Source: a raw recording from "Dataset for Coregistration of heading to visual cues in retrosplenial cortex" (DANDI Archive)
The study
The authors use two-photon calcium imaging in retrosplenial cortex of awake, head-fixed mice to ask how this region aligns the sense of heading with visual landmarks. A motor turns an air-floated circular chamber with wall cues around the mouse, which walks along with the floor while its head stays still. Local neurons, or axons arriving from other areas, are imaged.

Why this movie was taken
It is one of many recordings, not chosen for what it shows. Male mouse SKKS098; identical cues on opposite walls; lights on or off not recorded. One grey panel shows axons and boutons from higher visual areas AM/PM, virally labelled with GCaMP (6s in the file, 7b in the paper; brighter when an axon is active). The clip is an excerpt, 0 to 53.7 s, 180 frames about 0.3 s apart, each averaging 3 raw frames; 1.82 µm pixels, lightly smoothed, fixed contrast, no motion or bleaching correction. Chamber still 0 to 3.8 s (heading about 178°), then turning at about 20°/s to the end; back at the starting heading at 22.3 and 40.5 s. The opposite heading is passed at about 13 and 31 s.

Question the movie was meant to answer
Does the fluorescence of these axons change when the chamber turns, and is any change related to heading relative to the cues?

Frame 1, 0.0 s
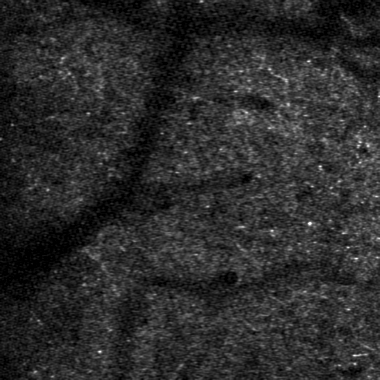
Axons from the higher visual areas AM and PM run through this patch of retrosplenial cortex, carrying visual signals that local neurons could combine with self-motion and head-direction input to anchor heading to landmarks. Only these incoming fibres carry GCaMP. When a spike invades a bouton, voltage-gated channels admit calcium, which drives transmitter release and brightens the indicator; slow calcium clearance and indicator unbinding stretch that brief event to roughly a second, so each bouton reports its recent firing.

The labelled fibres form a dense, dim felt, with scattered bright puncta that are probably boutons or small clusters of them, and a few short lengths of axon lying in the focal plane. The broad, branching unlabelled bands are most likely blood vessels, which contain no indicator and shade the tissue beneath; small round gaps may be vessels cut across or unlabelled cell bodies.

The chamber is still, so the mouse faces one fixed view, near 178°. Most of the axon field is dim, with only a sparse minority of puncta standing out. One frame cannot separate active boutons from those with high resting indicator. Rotation will sweep the cues past the eyes; because opposite walls match, cue-driven axons might respond twice per turn.

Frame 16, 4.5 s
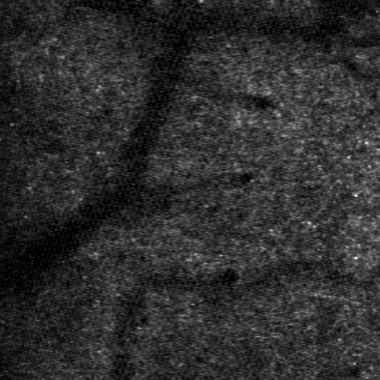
The AM/PM axons begin a faint field-wide rise in calcium about 0.7 s, or roughly 14°, into the turn. Signal has been flat or slightly falling through the fixed view, and now stands about 13% above it, in the felt on both sides of the large vessel. With the indicator's slow kinetics and so little of the cue scene swept past, the start of the turn, arousal or walking could each be the trigger.

The axons already varied under the fixed view: a short length of fibre in the upper right faded within about 1.5 s, and a bouton cluster around a small unlabelled gap at the right edge dimmed and returned. Spontaneous or movement-related firing could do this, but so could tissue motion.

Just as the felt begins to brighten, long-lasting puncta in separate regions, including a right-centre bouton bright through the fixed view, blur or dim together, while a thin axon in the lower right, already visible before the turn, remains. Probably the mouse's postural or walking movement jolted the cortex, so these losses should not be read as axons falling silent.

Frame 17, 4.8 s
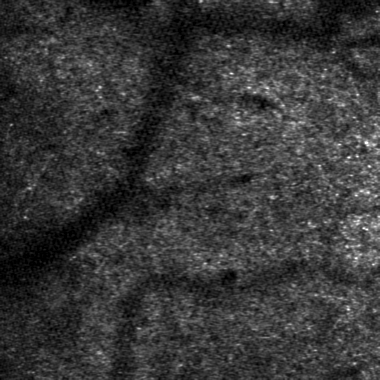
The AM/PM axons brighten strongly across the whole field, about 1 s and roughly 20° into the turn. The faint rise of 0.3 s ago has become an increase of about 40% over the fixed view. It is most conspicuous in the bouton-rich tissue at the right edge, but dimmer felt left of the large vessel rises by nearly the same proportion. The unlabelled vessels stay dark, so the extra signal comes from the labelled fibres. GCaMP can rise within 0.3 s, so many axons may be firing together as the cues sweep past, or with the mouse's movement or arousal.

The tissue has also moved, however. The thin axon in the lower right has faded into scattered beads, the long-lasting right-centre bouton is still blurred, and the small unlabelled gaps change outline. Some boutons may therefore have entered or left the focal plane, but a rise this even and proportional across regions is hard to make by refocusing alone. One passage through these headings cannot show heading tuning.

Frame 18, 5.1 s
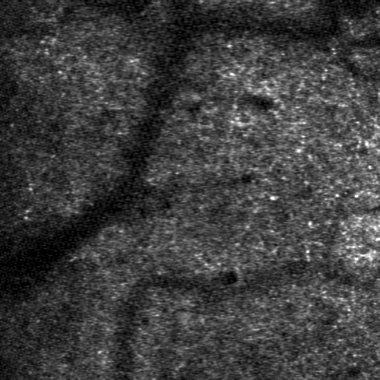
The AM/PM axons are still gaining signal about 1.3 s and 26° into the turn. The field is now about 60% above the fixed view, up from about 40% at 4.8 s, and felt on both sides of the large vessel shares the increase. A rise that climbs over three successive frames is not a flicker; it suits many axons firing repeatedly, with indicator signal accumulating faster than it decays.

Individual boutons now stand out from the felt. Two in the right-centre, already faint at 4.8 s, brighten in almost the same place, which makes them good candidates for real calcium entry. Below them a short row of beads appears, probably neighbouring boutons on one axon, which a single spike train could light together.

The small central gap has become rounder, a thin dark line appears at the right edge, and the short fibre lengths on the left have faded, so some boutons may simply have moved into focus. The large vessels keep their layout, though, so the general rise is more likely activity than a new imaging depth.

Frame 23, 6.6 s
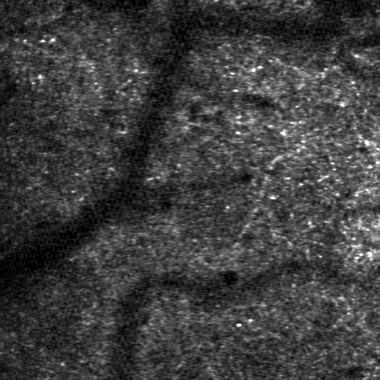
The AM/PM axons keep their raised signal as the turn reaches about 56°. The felt at the right edge has now stayed bright for about 1.8 s, longer than the roughly one-second trace of a brief event, so repeated firing is more likely than one burst, unless the tissue has settled at a more densely labelled depth.

A thin axon in the right-centre emerges by 5.4 s, but its lower stretch weakens, returns and weakens again while its upper curved stretch becomes clearest at 6.6 s. A spike would normally cross this distance within milliseconds, so the uneven timing points mainly to a tilted fibre moving through the focal plane. The upper vessel gap's changing outline supports this.

The bouton beside that axon stays bright throughout. Two neighbouring boutons in the lower centre, absent at 6.0 s, are bright at 6.3 and 6.6 s while the nearest round gap barely changes; they are better candidates for new firing, perhaps on one axon. Heading tuning still needs a repeat.

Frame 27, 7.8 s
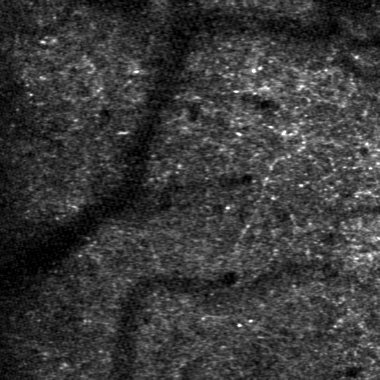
The AM/PM axons are losing part of their shared signal as the turn approaches 80°. The right-edge felt peaked near 5.4 to 6 s and has eased unevenly since; from 6.9 to 7.8 s the whole field falls by a further tenth, to about 45% above the fixed view. A gradual, partial fall suits calcium clearing as the strong start-of-turn firing slows rather than stops, although the gaps still change outline, so defocus could contribute.

Against this dimmer felt, the right-centre axon can be followed from its upper hook to its lower end, with beads that are probably en passant boutons, synapses spaced along the shaft. It was already nearly continuous at 6.9 s, and its middle stretch still varies, which supports a tilted fibre drifting through focus.

Individual boutons diverge: the one beside that axon fades by 7.5 s, while one to its left, already visible at 6.0 s, strengthens to 7.5 s beside a nearly unchanged gap, so each probably reports its own firing. The lower-centre pair also persists. A heading-related decline should recur near 26 s, and perhaps near 17 s, when the matching wall comes round.

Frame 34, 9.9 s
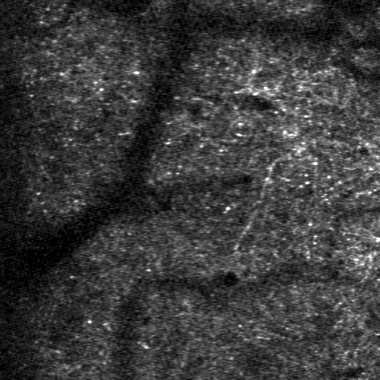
The AM/PM axons on the right regain signal after the dip near 80°: the felt and its boutons stay fairly dim until about 9.0 s, then brighten, most clearly by 9.9 s, roughly 120° into the turn. Renewed firing as another part of the cue scene sweeps past could do this, as could arousal or walking. Because the dip was brief, it is a weaker candidate for a heading-related decline.

The right-centre axon fades along its shaft around 8.1 s and returns as a smoother, continuous line by 9.9 s, while its upper hook gives way to a brighter bouton-rich patch. That exchange, with the small central gap blurring, again suggests a tilted fibre moving through focus.

Several boutons appear right of this axon at 9.6 to 9.9 s, perhaps newly active or newly in plane. The lower-centre pair weakens, partly returns, and is almost gone by 9.9 s, whereas the bouton beside its gap stays bright throughout, suggesting sustained firing or high resting indicator.

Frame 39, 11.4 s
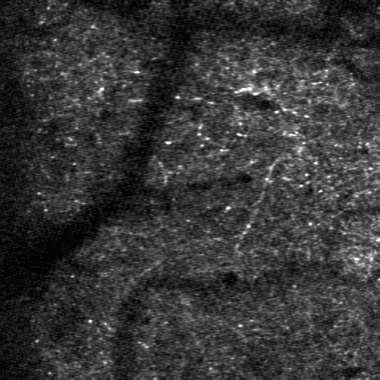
The AM/PM axons no longer change in step: the shared signal on the right eases while a few fibres strengthen, about 120° to 148° into the turn. Boutons along the upper edge of the upper vessel gap merge into a bright row by 10.2 s and stay bright. Beads right of the gap brighten at nearly the same time and stay bright too. Because the surrounding felt dims by 11.4 s, a general rise cannot explain this. One or a few axons may be firing repeatedly, though a small tilt could bring fibres beside the vessel into focus.

Motion still matters: a faint fibre emerges along the bend of the lower-left vessel from 10.8 s, probably by entering the plane, and the right-centre axon's lower stretch breaks up and rejoins.

The bouton left of that axon has now stayed bright across some 90° of heading, favouring high resting indicator or untuned firing; the one beside the axon has meanwhile gone dark. If heading drives the upper row or the beads, they should brighten again near 29 s, or near 20 s if matching walls suffice.

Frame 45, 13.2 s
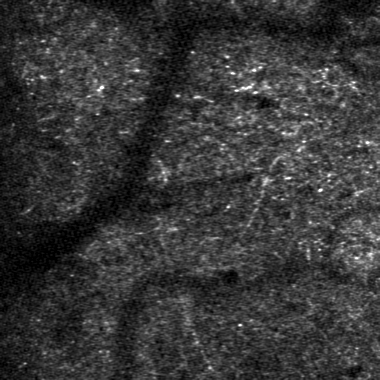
The AM/PM axons show no field-wide surge as the mouse passes the opposite heading near 13 s, where the identical walls should nearly restore the starting view. This gives no sign of a strong shared response to that view, though a response in a few axons could be missed.

The boutons above the upper vessel gap stay bright from about 128° to 188° of turn, so repeated firing would have to be broadly tuned or untuned; high resting indicator is also possible. The beads right of the gap separate from them, holding until about 12.6 s and mostly gone by 13.2 s, so the two groups probably belong to different axons or depths.

Focus is still drifting. A beaded fibre below the lower vessel emerges over about a second, its upper part first, far too slowly for a travelling spike, while the fibre at the vessel's bend disappears and many central puncta fade. The long-bright bouton left of the right-centre axon also dims by 13.2 s, perhaps for the same reason.

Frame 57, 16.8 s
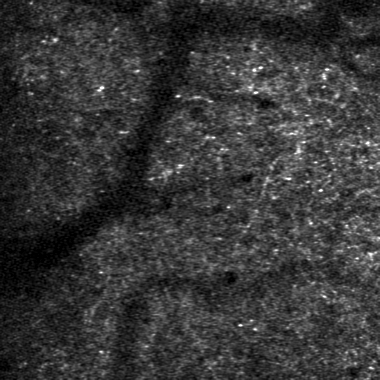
Single AM/PM axons now give the first clear half-turn repeats, as the turn goes from about 190° to 250°. The bouton beside the right-centre axon, bright at 5 to 7 s and dark by about 10 s, lights again from about 14 to 16.5 s, half a turn later. The bouton cluster below the bend of the large vessel, which brightened near 5.7 s, does so again near 14.7 s, and a lower-right bouton that peaked at 7.5 s peaks again at 16.5 s. Because opposite walls carry identical cues, two responses per turn are what cue-driven axons should show. Each bouton has its own preferred heading, so the field as a whole need not surge; it only swells slightly near 14.4 s, with no repeat of the shared dip at 260°.

The lower-centre boutons are a poorer case. One stays lit from 6.3 s onward, and the spot that joins it by about 15.6 s lies on the other side from its original, now faint, partner.

The row above the upper vessel gap breaks up, and the right-centre axon fragments at 15.6 s then rejoins while small gaps sharpen, so some focus drift continues.

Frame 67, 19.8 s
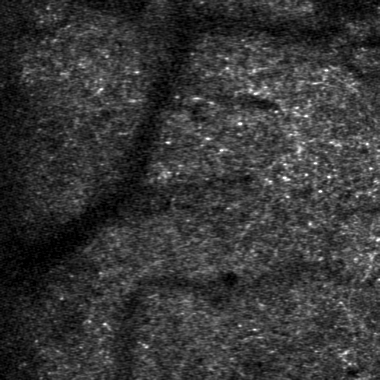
The AM/PM axons repeat their first-turn pattern half a turn later, as the turn goes from about 255° to 310°. The beads right of the upper vessel gap, bright near 10.2 s, return near 18.6 s. A bouton beside the right-centre axon's hook, which peaked at 10.2 s, peaks again at 19.2 s, and the bouton pair just below the gap, dim at about 17 s, is bright again by 19.8 s. These boutons peak at different moments, in the same order as before. Tissue rocking through focus should bring fibres back in reverse order on its return, so firing driven by the matching walls is the better explanation.

The row above the gap is a weaker repeat: it regains only a little signal near 18 s and stays far dimmer than at 10 s. A short axon toward the right edge strengthens from 18.3 s, without an equally clear earlier event.

Focus still shifts: the gap lengthens, and the right-centre axon is plain at 16.8 s but faint or broken in several frames after it. The lower-centre boutons weaken from 17.7 s. No field-wide surge occurs, as expected if different axons prefer different headings.

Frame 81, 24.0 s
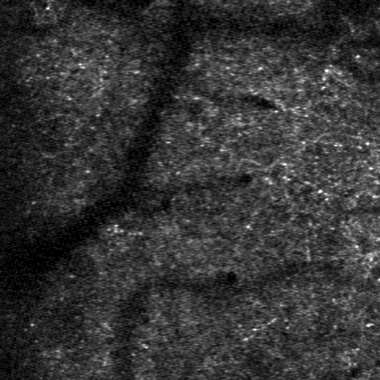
The AM/PM axons complete one full turn without repeating their first widespread brightening, although single boutons do repeat. The mouse faces the starting view again near 22.3 s, and the early headings where signal first rose come round by about 23.4 s, yet the field gains only about 8%. This favours rotation onset, arousal or adaptation to repeated cues as the source of the large first rise.

Locally, the bouton row beside the large vessel brightens at 23.4 to 24.0 s, the same cluster that brightened near 5.7 and 14.7 s. A right-edge bouton beside the small gap also peaks near 23.4 s, as it did at 14.4 s. Repeats at each half turn are what axons driven by identical opposite walls should give.

The pair just below the upper gap and a short upper-right fibre length, which strengthened at about 19.5 s, stay bright beyond 21 s; the upper-right length was last bright near 12 s, half a turn before. The row above the gap fades through 21.9 s.

The lower-centre pair is not evident at 24.0 s. A beaded axon emerges beside its site by 23.4 s, from firing or refocusing.

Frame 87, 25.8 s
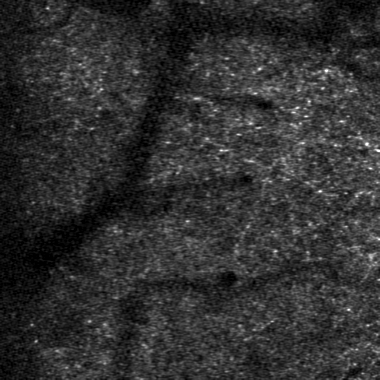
The AM/PM axons hand activity from one group of boutons to another as the second turn nears 80°. The bouton row beside the large vessel fades from 24.3 s and is nearly gone by 24.9 s, while the nearby lower gap changes little; that decay suits calcium clearing as the preferred heading passes. By 25.8 s a lower-right bouton is bright for the third time, after peaks at 7.5 and 16.5 s, each half a turn apart.

The shared signal falls by about 12% from its level near 23 s, across the felt left of the large vessel, in the lower field and at the right edge. It is a partial match to the dip one full turn earlier, but the weaker fall in between came before 17 s, so the summed signal follows heading less well than individual boutons do. Many boutons around the upper vessel gap stay bright or strengthen.

The upper gap blurs at 25.8 s and the right-centre axon partly reappears, so a small tilt or depth change accompanies this. The beaded lower-centre axon stays clear until 24.9 s, then dims along most of its length, as firing or defocus could produce. The lower-centre bouton pair does not clearly return.

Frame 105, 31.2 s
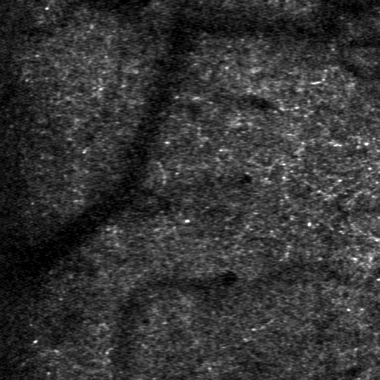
Many AM/PM boutons peak in sequence for a third time as the turn goes from about 75° to 180° of its second lap. A bouton near the lower end of the right-centre axon peaks at 26.1 s, the beads right of the upper gap at 28.2 s, the hook bouton at 28.5 s and the pair below the gap at 29.7 s. About half a turn earlier they peaked at 17.1, 18.6, 19.2 and 20.1 s, in that order. The short upper-right fibre, visible by 30.3 s, and the short right-hand axon also return. Such repetition is strong evidence for input locked to heading relative to the matching cues.

Because these preferred headings are spread out, the field shows no surge as the mouse passes the opposite heading near 31 s. The row above the gap does not clearly re-form near 29 s, so it is a poor example of the tuning.

Two boutons behave differently. The centre one has brightened slowly since about 20 s and is strong by 30 s. The right-centre one, bright since the fixed view, weakened by 27 s and recovers by 30 s. Neither course matches the half-turn cycle. A thin beaded axon at 27.6 and 28.5 s largely fades, from firing or shifting focus.

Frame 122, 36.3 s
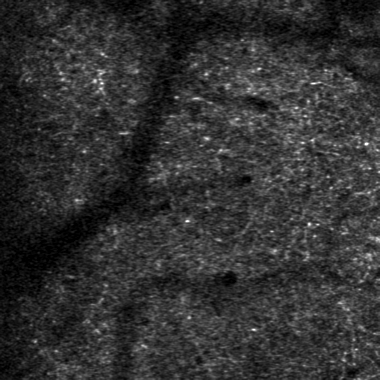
The AM/PM axons pass activity onward again from about 180° to 280° of the second turn, without a shared surge. The right-edge bouton beside the small gap peaks at 32.7 s, after 14.4 and 23.4 s. The bouton near the lower end of the right-centre axon and the lower-right bouton then peak together at 35.4 s, their fourth appearance at half-turn spacing, while the pair below the upper gap fades on cue to its low point near 36 s.

A bouton left of the large vessel does not follow this rhythm: it lights at about 31 s, is bright at 32.1 and 33.0 s, then falls to a faint spot by 34.5 s, with nothing comparable in earlier passes. Such a transient suits a burst followed by calcium clearance. Higher on that side, a short column of boutons brightens by 34.5 s and persists, also without an earlier match.

The centre bouton stays bright across roughly 150° of heading, and the right-centre bouton has been visible for most of the clip, so untuned firing or high resting indicator is likelier than narrow tuning for these two.

Some depth drift persists: a thin curved axon strengthens near the centre by 35.4 s, and the lower vessel gap becomes rounder by 36.3 s.

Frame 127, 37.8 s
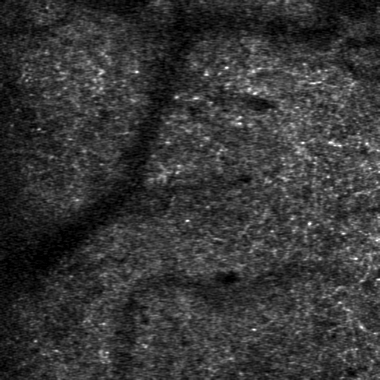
AM/PM boutons around the upper vessel gap light up on schedule near 290° to 307° of the second turn. Just below the gap, the bouton pair emerges from 36.9 s, its fourth return, and beads on the short right-hand axon strengthen from 37.2 s to a peak near 37.8 s, at nearly the heading where that axon peaked one full turn earlier. Their half-turn appearances, near 29.7 and 31 s, came within about 30° of the same phase, so firing driven by the matching walls explains them well.

Boutons above the gap also brighten from 37.2 s. They did so weakly at this heading one turn earlier but not near 29 s, and the gap lengthens as they appear, so refocusing may contribute to that row.

From about 37.5 s the whole field begins to brighten too, on both sides of the large vessel, which points to a shared influence such as arousal or walking added to the heading-locked firing. A bouton near the centre vanishes between 36.6 and 36.9 s, faster than GCaMP normally decays, which favours defocus, and the curved axon fades.

The long-lit centre and right-centre boutons persist.

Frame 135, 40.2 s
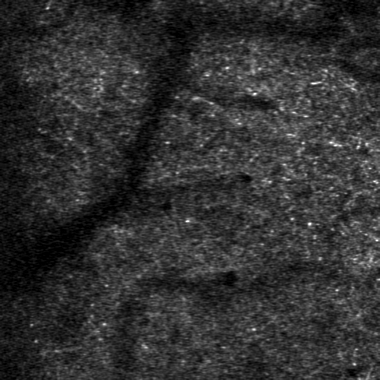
The AM/PM axons share a brief field-wide brightening that peaks near 38.4 s, then lose it before the mouse reaches the starting view. The felt left of the large vessel, in the lower field and at the right edge all rise by about 15% over 1 s and return to their former level by 40.2 s. No rise of this size came at this heading one turn earlier, so arousal or walking is a likelier cause than the cues.

On top of it, tuned boutons reach their expected peaks: the hook bouton at 38.1 s, the short upper-right fibre at 38.4 s and the pair below the upper gap at 38.7 s, each close to a whole number of half turns after its earlier peaks. The pair then dims gradually over about 2 s, as calcium clearance after firing would produce.

The boutons above the upper vessel gap shrink from a row to mainly one spot between about 38.1 and 39.0 s, broadly in step with the shared decline. A bouton beside the central gap is brightest at 38.7 s and weaker by 39.0 s, perhaps a brief burst.

By 40.2 s the lower-right axon is lost and another small gap sharpens, so refocusing probably contributes to the dimming. The centre and right-centre boutons persist.

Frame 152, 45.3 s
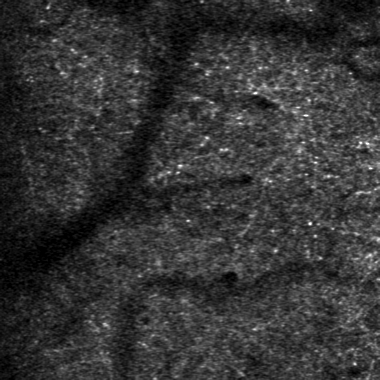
The AM/PM axons begin the third turn with a local event at the right edge rather than a shared surge. Boutons around the small gap there, and a beaded length leading away from it, brighten by 42.0 s, peak around 42.6 to 43.5 s and weaken by 44.4 s. Several neighbouring boutons rising and falling over about 2 s suits repeated firing in one or a few axons, followed by calcium clearance. One bouton in this group also peaked near 14.4, 23.4 and 32.7 s, close to half-turn spacing, so this is probably a stronger and slightly late instance of a heading-related response. The gap is less distinct during the peak, so refocusing could contribute.

The field is at a low point near 43 s and recovers by 45 s, when the bouton near the lower end of the right-centre axon peaks for the fifth time in five half turns. The right-edge and upper-right felt show no dip near 80°, so the shared decline of the first turn was not tied to heading.

The right-centre axon, with its upper hook, reappears from 44.4 s as the upper gap thickens and tilts, which points to some renewed depth drift. The right-centre bouton still persists.

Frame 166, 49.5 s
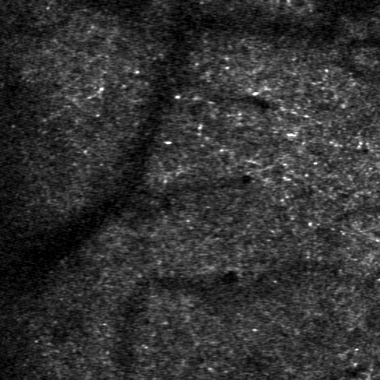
The AM/PM axons run through the same bouton sequence for a fifth time, from about 100° to 180° of the third turn. The hook bouton and the beads right of the upper vessel gap peak near 46.5 s, with the pair below the gap bright by then and the short right-hand axon following from about 47 s. These axons have now responded in every recent half turn, which makes heading-locked input from the matching cues much likelier than chance or drift.

Above the gap, one bouton is already lit at 45.3 s, and by 46.8 s a short fibre beside it brightens too, staying clear to 48.9 s and then shrinking back to mainly the bouton. Its half-turn record is patchy, so it is weakly tuned at best.

Left of the large vessel, the bouton that flared at about 31 s relights by 49.5 s, one full turn later but less brightly; a different bouton higher up, with a short fibre, brightens by 48.9 s.

Several boutons right of that vessel appear together by 48.9 s, while the right-centre axon is lost and the central gap becomes rounder, so some refocusing is likely. The felt shows no surge as the opposite heading approaches.

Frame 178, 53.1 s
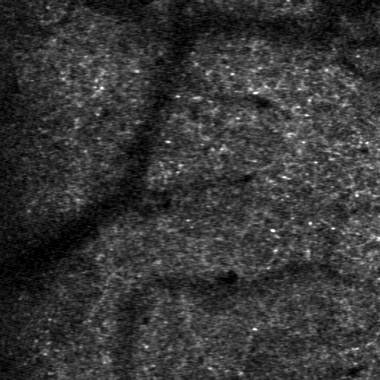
The AM/PM axons pass the opposite heading for a third time without a shared surge, but single axons keep their appointments to about 250° of this turn. The right-edge bouton beside the small gap peaks again near 51.3 s, roughly half a turn after its last response. The bouton beside the right-centre axon, hardly seen since the first half of the clip, returns at about 50 to 52.5 s, at the same heading phase as at 5 and 15 s, and the lower-right bouton peaks again at 52.5 s. Responses spread over different headings explain why the felt does not surge at any one of them.

The brightest newcomer is a bouton just left of the right-centre one. It appears by 50.1 s, brightens by 51.3 s and is still lit at 53.1 s while its neighbour stays visible, so sustained calcium entry is plausible. It gave no comparable response at earlier passes, so it is not evidence for heading tuning.

The right-centre bouton blurs, sharpens and blurs again, and a long lower-field fibre comes and goes, so some depth drift continues. Left of the large vessel, the short fibre is lost by 50.7 s, while the bouton relit at 49.5 s fades more slowly.

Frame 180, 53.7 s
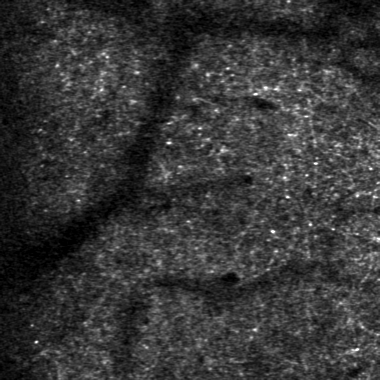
The AM/PM axons end the clip with a modest field-wide rise as the third turn nears 260°. Signal has climbed by about 14% since 50.4 s and is highest at 53.4 s, on both sides of the large vessel. It is too early in the turn to match the shared rise at 38.4 s, so arousal or walking is a likelier cause than heading.

Tuned boutons also contribute: the one near the lower end of the right-centre axon is at a peak at 53.4 s, its sixth at half-turn spacing, which again fits firing locked to the matching cues.

Above the upper vessel gap, one bouton was already lit at 53.1 s; by 53.4 s two neighbours brighten beside it, and all three hold at 53.7 s. This comes some 25° or more earlier than in the previous turn, and the gap again becomes more distinct, so refocusing or the shared rise may explain the row.

Depth still shifts a little: within 0.6 s the central gap rounds up and a thin upright fibre appears nearby. A bouton below the lower vessel dims sharply within 0.3 s, faster than GCaMP normally decays, favouring defocus. A lower-left bouton brightens progressively, as firing or refocusing could produce.

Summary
Axons from visual areas AM and PM bring scene information into retrosplenial cortex, where local neurons could combine it with self-motion and head-direction signals. Spikes open calcium channels in their boutons, so GCaMP reports recent firing, blurred over roughly a second.

Under the fixed view (0 to 3.8 s), most of the axon field was dim, with scattered bright boutons. From 4.5 s, about 0.7 s into rotation, the whole field brightened, to about 70% above its pre-turn level at 6.0 s. It declined by 8.7 s, partly recovered by 10.2 s, and stayed about 25% above the fixed view from 30 s to the end. Smaller shared rises came near 23, 38.4 and 53.4 s.

On top of this, many single boutons lit in turn as the chamber rotated, and did so again every half turn. Some fibres and vessel outlines also changed as the tissue shifted slightly in depth.

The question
Yes to both parts, with limits. Fluorescence rises when the chamber turns: 4.8 to 7.2 s is over 50% brighter than 0 to 3.8 s. A second recording from this mouse shows a similar onset rise; in two other mice it is smaller. Arousal or walking at motor onset could contribute, because the rise does not recur at the same heading (22.3 to 24.0 s).

Heading dependence appears in the pattern of active boutons, not in the summed signal. The pattern resembles itself most after about 9 s and 18 s, a half and a full turn, and least in between. About a quarter of the 600 brightest spots repeat their time course each half turn; almost none do at spacings such as 150° or 210°. Examples are the pair below the upper gap (10.2, 20.1, 29.7, 38.7, 46.2 s) and a bouton near the lower end of the right-centre axon (8.4, 17.1, 26.1, 35.4, 45.0, 53.4 s). Two peaks per turn are what identical opposite walls should produce. Depth drift alone is a poor explanation: boutons recur in the same order, not in reverse, and the sizes of the vessel gaps do not follow the half-turn cycle well. The clip cannot say whether vision, eye movements or an internal direction signal drives the boutons, since lighting is not recorded. The same repeat is weaker in the second recording from this mouse and not evident in the two other mice, so it needs motion-corrected averages over more turns.

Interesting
1. Preferred headings are spread around the half turn, with a cluster at about 120° to 150°, so the population covers many headings while its sum stays nearly flat. I am fairly confident of the half-turn repeat. In rats, many retrosplenial neurons fire in two directions in spaces with twofold symmetry, and multidirectional firing can persist in the dark [PMC9761682]. Turning the lights off, or making one wall different, would show whether these inputs follow the cues.

2. Some boutons do not follow the cycle. The right-centre one is bright from the first frame and visible for most of the clip; the centre one brightens slowly to about 30 s and lasts. High resting calcium, heavy expression or untuned firing could explain them. A co-expressed calcium-insensitive red label, with AM/PM silencing, would separate these.

3. The initial rise looks strongest at the right edge but is roughly proportional everywhere, about 65 to 90%. A brain-wide change such as arousal, scaling all inputs, could do this, as could many axons responding to the first visual motion. Confidence is low. Pupil and running records, and repeated starts, would distinguish them.

